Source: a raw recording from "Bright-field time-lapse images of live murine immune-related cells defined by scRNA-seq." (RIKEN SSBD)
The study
The depositors filmed single live mouse cells, then isolated each with an automated cell picker and assigned its type by single-cell RNA sequencing. One set covers three cell lines (T cell, leukemia, hematopoietic progenitor); the other covers primary blood CD4+ T, CD8+ T and B cells.

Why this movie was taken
It is one of many recordings in a collection pairing live-cell images with sequencing-defined types, and was not chosen for any event, so it may be uneventful. It shows one cell typed as the leukemia line, imaged in a mixture of the three lines (inferred from the file name). Label-free greyscale bright field, Nikon Ti2-E, 20x, one focal plane; brightness is optical contrast and depends on focus, not a reporter. Single panel, 30 frames, 1 min apart, 0 to 29 min. The field is 32 x 32 µm, enlarged 4x from 100 x 100 px (0.08 µm per pixel as shown), with fixed contrast and no averaging. The crop appears re-centred on the cell (inferred), so travel cannot be read. No treatment or stimulus is recorded; medium, temperature and substrate are unknown. No internal structure is labelled.

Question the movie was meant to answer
What do the outline, size and internal texture of this cell look like over 29 min, and do they change?

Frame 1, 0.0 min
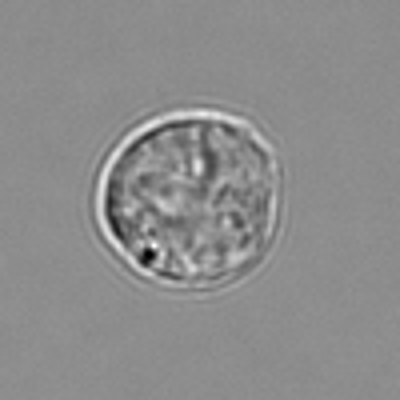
This leukemia-line cell sits as a single rounded, unpolarised body, with no neighbour in the field and no stimulus recorded. It is roughly 14 µm across, larger than the 6–8 µm usual for a resting mouse lymphocyte and in keeping with a cycling blast-like line. Cortical actomyosin tension under the membrane, balanced against internal pressure, can hold a blood-lineage cell in this shape; polarising, blebbing or dividing would alter the outline. Roundness is this cell's present state rather than a fixed trait of the line: three other cells typed to it in the same collection carry a rear stalk and ruffled fronts, and some chronic lymphocytic leukaemia cells polarise spontaneously (PMC7010256). Rounding before division could look the same. Here the edge is smooth and continuous, apart from slight flattening and a shallow corner on one shoulder, so the cortex appears intact, with no bleb, uropod or cleavage furrow.

Contrast comes from refractive index. The mottled interior probably combines nuclear chromatin with mitochondria and vesicles, and in cells like this the nucleus typically fills most of the volume. No nuclear envelope can be traced with confidence; the short band running inward from the cortex could be a nuclear fold or cleft, but that is a guess. One compact, highly refractile granule lies just inside the cortex, perhaps a lipid droplet or lysosome, although a particle on the surface would look similar.

The cell looks viable, though bright field alone cannot prove it.

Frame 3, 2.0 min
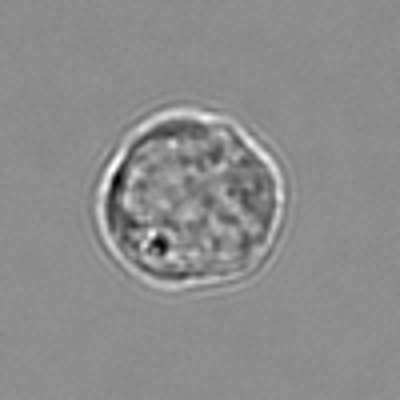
The cell's cortex is no longer uniformly balanced: over two minutes the rounded outline becomes a soft polygon, with flattened facets on the shoulder and underside and low, broad lobes between them. Overall width stays near 14 to 15 µm, so this looks like local reshaping rather than swelling or shrinkage. The lobes and facets depart from a smooth ellipse by only about 0.3 to 0.4 µm, so they are shallow. Uneven actomyosin tension probably drives them, with contracted stretches flattening while cytoplasm pushes out weaker ones. Smooth dark crescents widen beneath two lobes; they may simply be refraction at a steep or tilted edge, so they do not show that fluid has entered. No discrete bleb or sustained polarity is visible.

The refractile granule stays by the cortex at 1 min, then sits about 1 µm further inward at 2 min. Cytoplasmic flow, motor transport or slight cell rolling could all do this. The inward band is already lost at 1 min, which weakens my nuclear-fold guess: a stable fold should persist, unless rolling or focus hid it.

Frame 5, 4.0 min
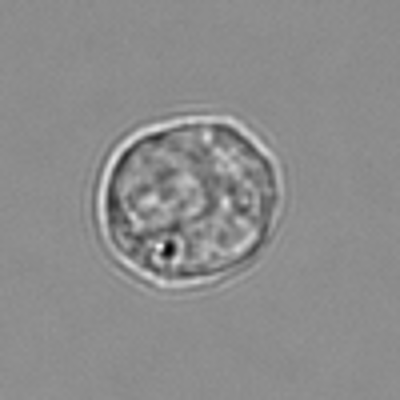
The cell keeps shifting where its cortex yields, without settling on a front or rear. The two lobes from 2 min flatten by 4 min, as expected if contraction returns to those stretches, though neither actin nor myosin is visible here. Their dark crescents narrow too, but edge tilt or refraction could do that without any bleb being pulled back. A corner sharpens beside the granule at 3 min, standing out by roughly half a micrometre, and softens by 4 min. Width holds near 15 µm while the other axis shortens slightly, suggesting reshaping rather than volume loss.

The granule moves over 1 µm toward the cortex, then partly back. This reversal argues against steady one-way transport and favours being carried by cytoplasmic flow or cell rolling.

A rounded domain bounded by an arc now stands apart from coarser, granular cytoplasm. It may be an off-centre nucleus, but changing focus or orientation could produce the same boundary.

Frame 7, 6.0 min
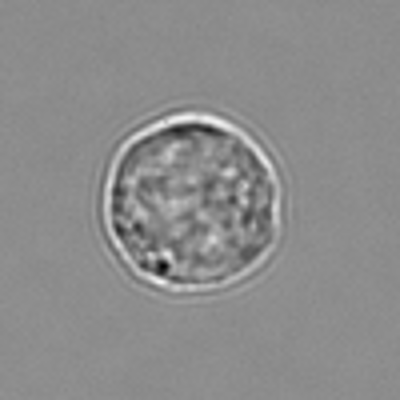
The cell rounds up overall while its cortex keeps yielding in new places. Its long axis shortens from about 14.6 to 14 µm as the short axis lengthens by a similar amount, so the cell is redistributing volume rather than losing it. At 5 min the underside membrane near the granule stands off from the textured cytoplasm over a thin sliver, ending in a small notch; by 6 min that edge is nearly smooth. A shallow bleb retracting would explain this, as would membrane tilting back into the focal plane. A dark crescent now underlies a low dome on the opposite side, but a steep edge can refract light the same way, so it is weak evidence of pressure relief there.

The granule moves over 1 µm outward, mostly by 5 min, and ends against the cortex. It has stayed in the same sector of the cell, so large in-plane rolling is unlikely; local flow, motor transport or out-of-plane rotation remain possible.

The arc-bounded domain is gone by 5 min, which weakens my off-centre nucleus reading, although focus or tilt could hide a real nuclear edge.

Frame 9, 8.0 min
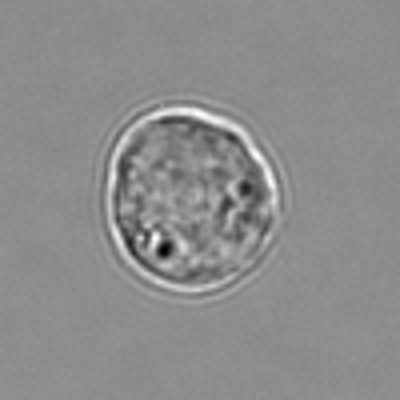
The cell's cortex stays restless, and it now yields along one shoulder. At 7 min this shoulder pulls into a straight facet ending in a blunt corner; by 8 min two shallow indentations flank a low bulge, as expected if contracted cortical stretches border a weaker one. The dark crescent under the 6 min dome thins at 7 min, which could be a change in edge tilt rather than a bleb refilling. The cell lengthens slightly, to nearly 15 µm, while narrowing to about 13.5 µm, so there is still no clear swelling or shrinkage.

The granule moves about 1 µm inward, mostly by 7 min, another reversal that fits passive carriage better than directed transport. Its larger, ringed appearance at 7 min probably reflects a change in depth, not growth. A second compact granule appears near the opposite flank at 8 min, probably moving into focus rather than forming anew. Coarse organelles now lie mainly at the periphery around finer central texture, which modestly revives the idea of a large nucleus, although no envelope is traceable.

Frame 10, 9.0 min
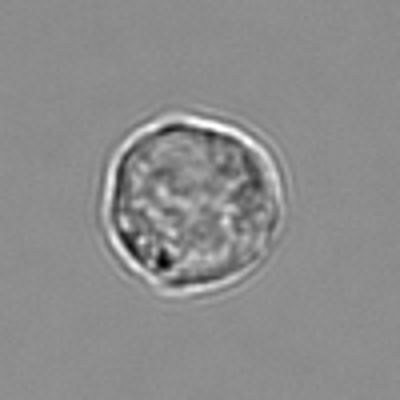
The cortex relaxes along the shoulder and tightens elsewhere, so the cell's deformation changes site again. The two indentations from 8 min smooth into one gentle convex arc, which fits local loss of contraction there; the dark band beneath the adjoining flank may be edge refraction and adds little. Meanwhile a blunt corner forms at the pole next to that shoulder, and the cortex by the granule straightens and ends in a small notch, probably a new contracted stretch. Both axes return to about 14 µm, so the cell rounds up without clear volume change.

The main granule shifts roughly 0.5 µm toward the notched cortex, another small reversal within the same sector. Its tapered shape may reflect tilt, depth or an overlapping neighbour. The second granule is no longer distinct, supporting a passage through focus. Coarse texture now crosses the cell centre, weakening the 8 min picture of peripheral organelles around a large nucleus, though organelles above or below a nucleus could look the same.

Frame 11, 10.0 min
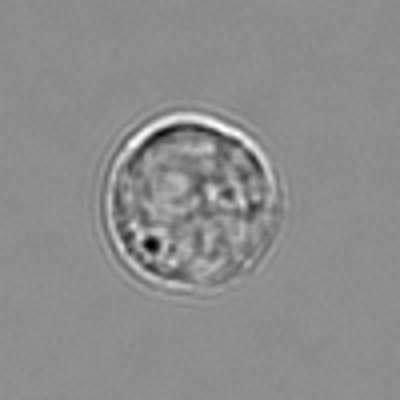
The cell releases its most recent cortical contractions and becomes rounder. The blunt corner, straight facet and notch seen at 9 min smooth into a continuous curve, as expected if local actomyosin tension evens out within a minute. Both axes stay near 14 µm, so there is still no clear volume change. Only the flank across the underside from the granule stays uneven: its edge is faint and slightly flattened over pale cytoplasm. This side has been the fainter part of the rim since the movie began, which favours a lasting tilt or focus difference over a new fluid-filled bleb.

The main granule moves about 1.6 µm along the cortex and slightly inward. This mostly sideways shift fits cytoplasmic flow or slight in-plane rotation, though motor transport remains possible. It looks round again, with a smaller granule nearby, so the 9 min taper may have been an overlapping neighbour. A smooth domain about 3 µm across near the centre could be a nucleolus, but focus may also have created it.

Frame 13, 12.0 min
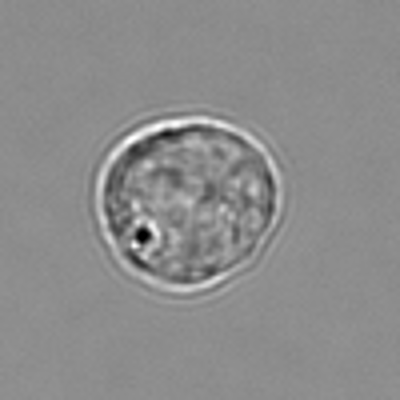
The cell's cortex tightens into facets again, then relaxes on one side while pinching on another. By 11 min, a straight facet forms on the shoulder above the granule, and the faint underside flank regains a firm, textured edge, most simply because tilted membrane comes back into focus. By 12 min, the shoulder bows outward, suggesting pressure relief there, while the underside flank indents between two gentle bulges, probably a local contraction. A single shallow dent is not a cleavage furrow.

The cell lengthens across the field from about 14 to nearly 15 µm, while the other axis rises to about 14.5 µm and falls back. The hidden depth could offset the slightly larger outline, so swelling is not established.

The granule shifts less than about 1 µm, mostly along the cortex and within the same sector. The smooth central domain is no longer distinct by 11 min, weakening the nucleolus guess.

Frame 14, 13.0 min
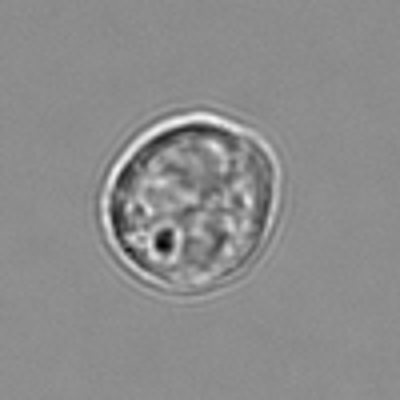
The cell releases one cortical pinch and makes another elsewhere, so deformation still moves around the surface within a minute. The underside dent from 12 min rounds out, supporting a transient local contraction rather than the start of a furrow. On the opposite shoulder a shallow notch appears beside a low bulge, probably a contracted stretch next to a weaker one. A smooth strip under the bulge could be fluid cytoplasm, but edge tilt would look similar. The shoulder above the granule flattens again. The cell is about 14 µm on both axes, with no clear volume change.

The main granule moves roughly 1.5 µm, inward and along the cortex toward the underside, one of its larger one-minute shifts. Flow, motor transport or rotation could carry it; its broader, ringed look suggests a depth change, not growth. A short arc appears inside the notched shoulder, possibly a nuclear edge, but earlier arcs did not last. The underside edge is faint again, as it often is on this side, so tilt or focus is the likeliest cause.

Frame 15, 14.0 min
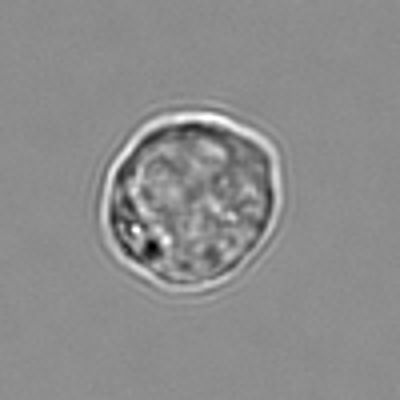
The cortex tightens at several sites at once, turning the rounded cell into a soft polygon. The notch from 13 min opens into a straighter facet ending in a blunt corner, while the shoulder above the granule and the cortex just below it dip slightly inward. Several contracted stretches separated by weaker ones would explain this. Textured cytoplasm now fills much of the smooth strip under the former bulge, consistent with a shallow bleb refilling or retracting. Both axes stay near 14 µm, so volume need not have changed.

The main granule moves about 1 µm back toward the cortex, reversing its inward shift and again favouring passive carriage. Its ring breaks up and small refractile spots appear beside it, probably reflecting altered depth. The underside edge is sharp again, supporting tilt or focus as the cause of its earlier faintness.

A curved boundary now separates coarse organelles around the granule from finer central texture. This is a plausible nuclear edge, but earlier arcs faded within minutes.

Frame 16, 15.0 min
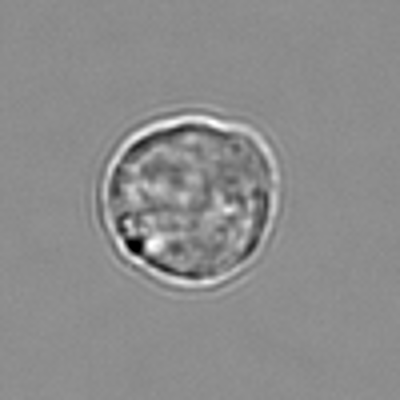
The cell releases the contracted stretches around the granule and pinches more tightly at the opposite shoulder. There, the facet from 14 min becomes a shallow notch beside a low, rounded bulge with fine, smooth cytoplasm beneath it. A weak stretch yielding next to a contracted one would explain this. The notch and bulge resemble those at 13 min on this shoulder, but dents have come and gone all around the cell, so two occurrences do not mark a special weak site. The dip above the granule rounds out, and the overall polygon softens. The cell's outline shrinks slightly, to just under 14 µm on the shorter axis, but unseen depth could offset this.

The main granule moves about 1.3 µm outward and ends against the cortex, continuing its in-and-out movement within one sector. The neighbouring refractile spot stays on its inner side and looks broader, so the two may be a linked pair of organelles, or optical parts of one.

The curved boundary from 14 min survives only as a short fragment, again weakening the nuclear-edge reading.

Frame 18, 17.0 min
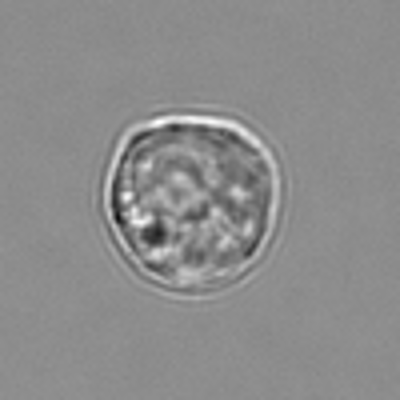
The cell releases its paired notch and bulge, then tightens into facets elsewhere, so cortical tension is still redistributing without a fixed front. By 16 min the notched shoulder opens out, and a smooth crescent under the adjoining flank could be a brief, shallow bleb or only a tilted edge. By 17 min the cortex there straightens, while the pole opposite the underside flattens between two blunt corners, as expected of freshly contracted stretches. The underside edge is faint over pale cytoplasm, as it has often been, so its slight outward bow may be tilt or focus rather than pressure relief. Both axes stay between about 13.3 and 14 µm, with no clear volume change.

The main granule moves about 1 µm along the cortex, then roughly 1.7 µm inward and back, becoming ringed and then diffuse as its depth probably changes. Its bright neighbour at 15 min does not persist as a distinct partner, weakening the linked-pair idea.

A curved boundary around finer central texture appears at both 16 and 17 min, modestly reviving the nuclear-edge reading.

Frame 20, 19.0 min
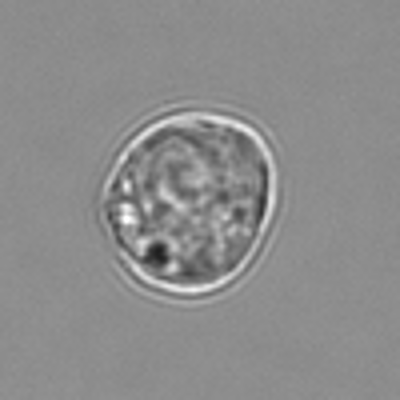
The cell releases the facets at its flattened pole, then tightens along two opposing flanks. By 18 min that pole is a smooth dome, probably from relaxed cortex. By 19 min the straightened flanks leave the cell slightly elongated obliquely, about 14.5 by 13.3 µm. On the flank beside the refractile organelles, a faint kink at 18 min sharpens into a blunt corner at 19 min, as cytoplasm would bulge between contracted stretches. One corner does not establish polarity. The underside edge, usually the faintest, sharpens and texture reaches it, most simply through refocus.

The main granule moves about 1.7 µm toward the underside cortex over two minutes, without reversing. The bright organelles that flanked it stay behind, widening the gap from roughly 1.5 to 4 µm if they are the same ones. Rigid in-plane rotation cannot explain that; flow, transport or tilt could.

The arc around finer texture vanishes at 18 min and returns in much the same region, as a nucleus passing through focus might.

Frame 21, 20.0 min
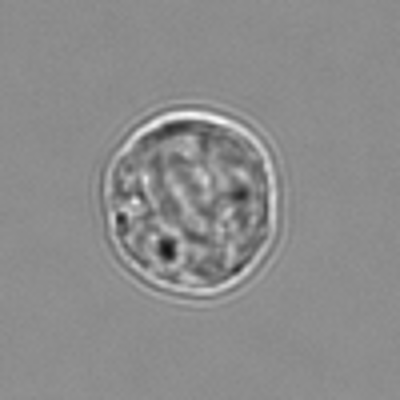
The cell relaxes the blunt corner on its organelle-rich flank and tightens elsewhere, so that corner was not an emerging front or rear. The flank is now a nearly straight wall with a slight dent where it meets the upper shoulder, while the opposite lower shoulder becomes a facet ending in a new blunt corner, probably a freshly contracted stretch. The top dome keeps its dark under-rim crescent, which may be refraction at a steep edge and need not mean the cortex yields there. The cell stays about 14.5 by 13.6 µm, with no clear volume change.

The main granule moves about 0.8 µm inward and along the underside, ending its two-minute run toward the cortex. The bright organelle pair is replaced by one small bright spot and a dark granule against the membrane. Contrast can invert with depth, so this may be the same organelles tilting or moving vertically. A granule near the opposite flank also darkens.

Oblique bands replace the arc from 19 min. They could be nuclear folds, but the changed focus or orientation leaves the nuclear boundary unresolved.

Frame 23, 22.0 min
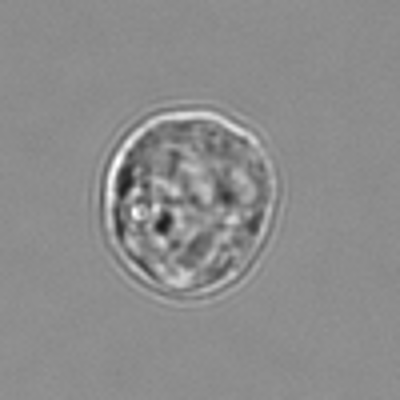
The cell keeps switching which stretches of cortex contract and which yield, still without a lasting front or rear. The lower-shoulder facet and corner from 20 min round out by 21 min, while the organelle-rich flank kinks sharply, with a faint low bulge beside the kink. By 22 min that flank is a smooth arc, as expected if the contracted stretch releases; dark pockets beneath it could be fluid cytoplasm or edge refraction. The top dome then flattens and a shallow dent forms on the shoulder beside it, probably new contraction. The outline widens briefly at 21 min and returns, so volume change is not established.

The main granule moves about 2 µm inward over two minutes and now lies about 4 µm from the nearest cortex, the deepest in projection so far. It has moved inward each minute since 19 min, a longer run than its earlier back-and-forth steps. Its gap to the bright organelle near the flank closes from about 4.5 to 2 µm, if this is the same organelle. Slow out-of-plane rolling, flow or motor transport could each carry it. The oblique bands vanish by 21 min, weakening the nuclear-fold guess.

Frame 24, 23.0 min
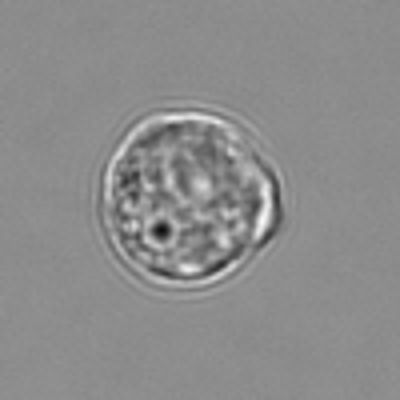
The cell pushes out its most distinct protrusion so far, a low cap about 7 to 8 µm wide that stands roughly 1 µm off one flank. Angular junctions mark both ends, and the curve of the main cell body seems to continue beneath it. A broad, shallow bleb would look like this: membrane separates from the cortex, or a weak stretch gives way, and internal pressure drives fluid in. A flat actin-driven ruffle is also possible. The reversed rim contrast suggests this edge lies at a different depth, so tilt may exaggerate its height. The cap forms beside the shoulder that dented at 22 min, so contraction there may have raised the pressure, though this is a guess.

The cell shortens by about 0.6 µm along one axis and widens slightly toward the cap, favouring redistribution over swelling. The main granule shifts only about 0.7 µm and stays some 2.4 µm from its bright neighbour; its round, ringed look probably reflects depth. One protrusion does not establish polarity.

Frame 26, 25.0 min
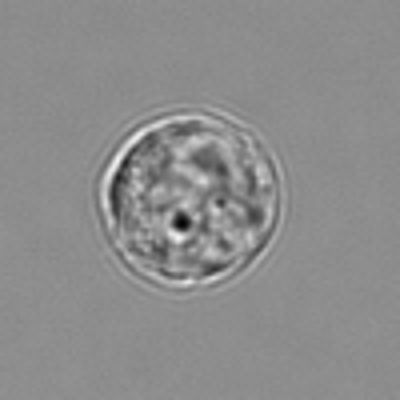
The cell reabsorbs its most distinct protrusion within two minutes, so the 23 min cap was not the start of lasting polarity. By 24 min its sharp junctions are gone but a pale margin up to about 1 µm wide remains outside an inner arc; by 25 min that flank is smooth, with texture reaching the edge. In other cells, blebs retract over about 1–2 minutes as a new cortex forms beneath the membrane and contracts (PMC4632591), so this timing fits a shallow bleb, although tilt or a short-lived ruffle remains possible. Meanwhile the opposite, organelle-rich flank straightens between kinks at 24 min, then bows into an arc ending in a blunt corner. Both axes end near 14 µm, with no clear volume change.

The main granule moves 1.5 to 2 µm inward by 24 min and then hardly moves, lying nearly 5 µm from the nearest cortex. It began the movie against the cortex, so it has now been carried well under, over or into the cell body; slow out-of-plane rolling or transport could do this. Small dark spots appear centrally at 24 min, but only one is distinct at 25 min, probably through changing depth. A smooth domain near the upper shoulder could be nuclear, but no envelope is traceable.

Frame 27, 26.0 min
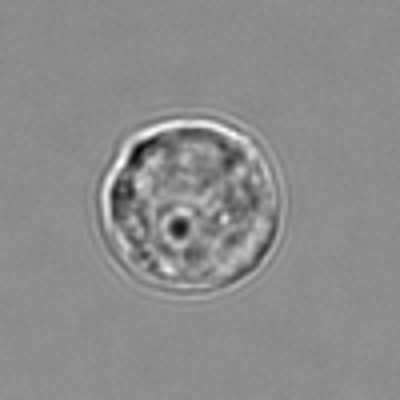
The cell pinches its cortex inward again, this time midway along the flank that had bowed into a smooth arc at 25 min. A shallow dent now separates two low bulges, which suggests a freshly contracted actomyosin stretch between two yielding ones. Dark patches lie beneath the bulges, but edge refraction could make these without fluid entering. The opposite shoulder and underside round out. Both axes stay near 14 µm, so volume need not have changed, and a single one-sided dent is not a furrow.

The main granule barely moves relative to the cell, but it gains a clean concentric ring, most simply a change in depth. A bright spot appears close to where the small dark one lay, at a similar gap of about 3.6 µm from the main granule. If it is the same organelle, slight tilt with contrast inversion fits better than transport.

The smooth domain near the upper shoulder is no longer distinct, weakening that nuclear guess. Finer texture now fills a broader central region with coarser material around it, a plausible nuclear position but without a traceable envelope.

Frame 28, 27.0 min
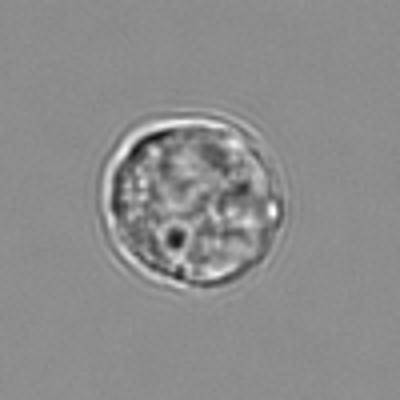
The cell releases the pinch seen at 26 min and moves its deformation to the opposite flank. The dent rounds into a smooth arc, and small bright granules appear beneath it where dark patches lay, through organelles moving in or a change of focus. Opposite, the cortex straightens below the upper shoulder and ends at a low bump roughly 2 µm wide, probably a weak spot beside a contracted stretch. A faint margin outside that straight edge could be tilted membrane or a shallow bleb. The underside also kinks slightly near the main granule. Overall size stays near 14 µm.

A highly refractile spot appears within the bump. It may be an organelle carried in, a surface particle, or membrane curvature focusing light. The inner bright spot from 26 min may survive as a more diffuse patch, so the two need not be the same. The main granule moves about 1.2 µm toward the underside cortex, keeping its ring; this ends its inward run since 19 min. Curved bands now cross the finer central texture, so the nuclear boundary remains unresolved.

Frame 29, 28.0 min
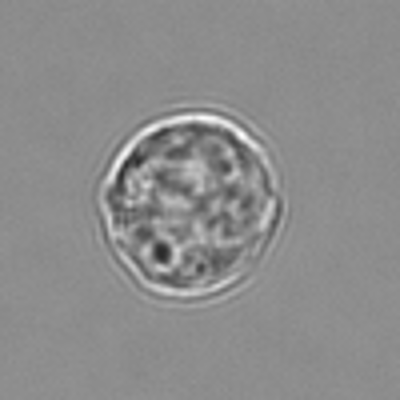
The cell relaxes the straight stretch below its upper shoulder and tightens next to the main granule. The shoulder rounds into a continuous edge, and the faint margin outside it disappears, as a retracting shallow bleb or membrane tilting back into focus would explain. Beyond the shoulder, the low bump spreads into a longer, shallower bulge with angular ends, probably a weak cortical stretch yielding more broadly. Its compact refractile spot becomes a streak over 2 µm long following the membrane, which favours curved membrane focusing light over a carried-in organelle. Near the granule, the underside kink gives way to a straight facet ending in a blunt corner, and a small kink appears on the organelle-rich flank. The shorter axis lengthens by about 0.4 to 1 µm depending on where the rim is taken, so changed rim focus prevents a reading of swelling.

The main granule moves about 1.6 µm toward the faceted cortex. It has now returned nearly 3 µm outward in two minutes, faster than its inward run, and lies about 2.5 µm from the nearest cortex. Smaller dark granules become distinct near the underside and the upper shoulder, probably through changing depth. No nuclear envelope is traceable.

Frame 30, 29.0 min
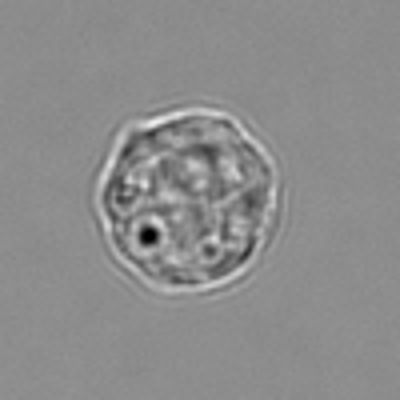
The cell ends the movie still redistributing cortical tension, with no lasting front, rear or furrow. The angular bulge from 28 min becomes a smooth edge and its refractile streak disappears, consistent with a relaxing weak stretch and favouring curved membrane over an organelle. The flank kink also smooths, while the shoulder above the granule pinches into a shallow notch and the opposite shoulder straightens, probably through new local contraction. The facet by the granule largely persists. The outline stays about 14 by 14.5 µm, so neither sustained swelling nor shrinkage is evident over 29 min.

The main granule moves about 1.1 µm, mostly along the cortex toward the organelle-rich flank; its darker centre and cleaner ring probably reflect depth. If the smaller underside granule is the same one, their gap widens from 3.4 to about 5 µm, which rigid in-plane rotation cannot explain but flow, transport or tilt could. A straight line about 3 µm long crosses the interior, perhaps a nuclear fold, but the nucleus remains unresolved.

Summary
This single leukemia-line cell stays round and keeps its size while reshaping its surface in small, short-lived ways. Actomyosin tension beneath the membrane is known to balance internal pressure in rounded cells. Here that balance probably shifts locally, so contracted stretches flatten or dent while weaker ones bow outward.

The cell starts nearly round (0 min), becomes a soft polygon by 2 min, and forms a corner and notch at 9 min that smooth by 10 min. A notch and bulge appear at one shoulder at 13 and 15 min. Most of these features depart from a smooth ellipse by only about 0.2 to 0.6 µm. At 23 min a low cap about 7 to 8 µm wide stands about 1 µm off one flank; it has flattened at 24 min and is gone by 25 min, as a shallow bleb might be. New facets and a notch mark the last frame (29 min).

Inside, one refractile granule steps about 0.3 to 1.7 µm a minute. It begins against the cortex, runs inward from 19 to 26 min until it lies nearly 5 µm from the nearest edge, then returns almost 3 µm outward by 28 min. No lasting front, rear or cleavage furrow forms.

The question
The movie answers the outline and size parts clearly within one focal plane, and the texture part only partly. The outline changes nearly every minute, and its shape at one minute barely predicts the next. Size holds near 14 to 15 µm without a trend, with brief dips to about 13 µm on the shorter axis; unseen depth prevents a volume measurement.

The interior stays granular throughout, but apart from the main granule its pattern is largely replaced each minute, so smaller organelles cannot be followed reliably. Changes in focus or tilt cannot be separated from organelle movement, and no nuclear envelope is traceable. The dark crescents under the rim do not track outward bulges and the rim is fainter on one side for most of the movie, so neither is good evidence of blebs.

This cell does not typify its line. Three other cells typed as leukemia keep elongated, polarised shapes with a rear stalk and ruffled fronts for much of their recordings, whereas the T-cell-line and progenitor-line cells compared are round, with similar facets and notches.

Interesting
1. The cell is round while others of its line polarise. It could be between migratory phases, preparing to divide, or poorly attached; no division is seen. Some chronic lymphocytic leukaemia cells likewise polarise spontaneously while others stay round (PMC7010256). Cell-cycle genes in this cell's own transcriptome, and longer filming, would separate these ideas.

2. The cortex deforms and recovers within about a minute without polarising, and no site yields clearly more often than chance. This could be unstable actomyosin tension in an unstimulated cell. The shape changes are visible but near the pixel size; the mechanism is uncertain. Faster, sharper imaging of labelled actin and myosin, with and without blebbistatin, would test it.

3. The 23 min cap could be a broad bleb or a brief ruffle. I slightly favour a bleb: its rim is smooth, and its loss within two minutes matches the 1–2 minutes reported for bleb retraction (PMC4632591). Ruffles can also be brief, and tilt may exaggerate the cap. Imaging membrane and actin in three dimensions would help, since a bleb begins without filamentous actin (PMC3989058) and a ruffle is rich in it.

4. The main granule's inward run and quick return could be out-of-plane rolling, which would carry a cortical granule across the middle in projection, or transport within the cell. Confidence is low because depth is unknown. Fast z-stacks with lipid-droplet and lysosome dyes would decide. Nocodazole could test a microtubule role, but it also activates RhoA and promotes blebbing in T cells (PMC2808253).

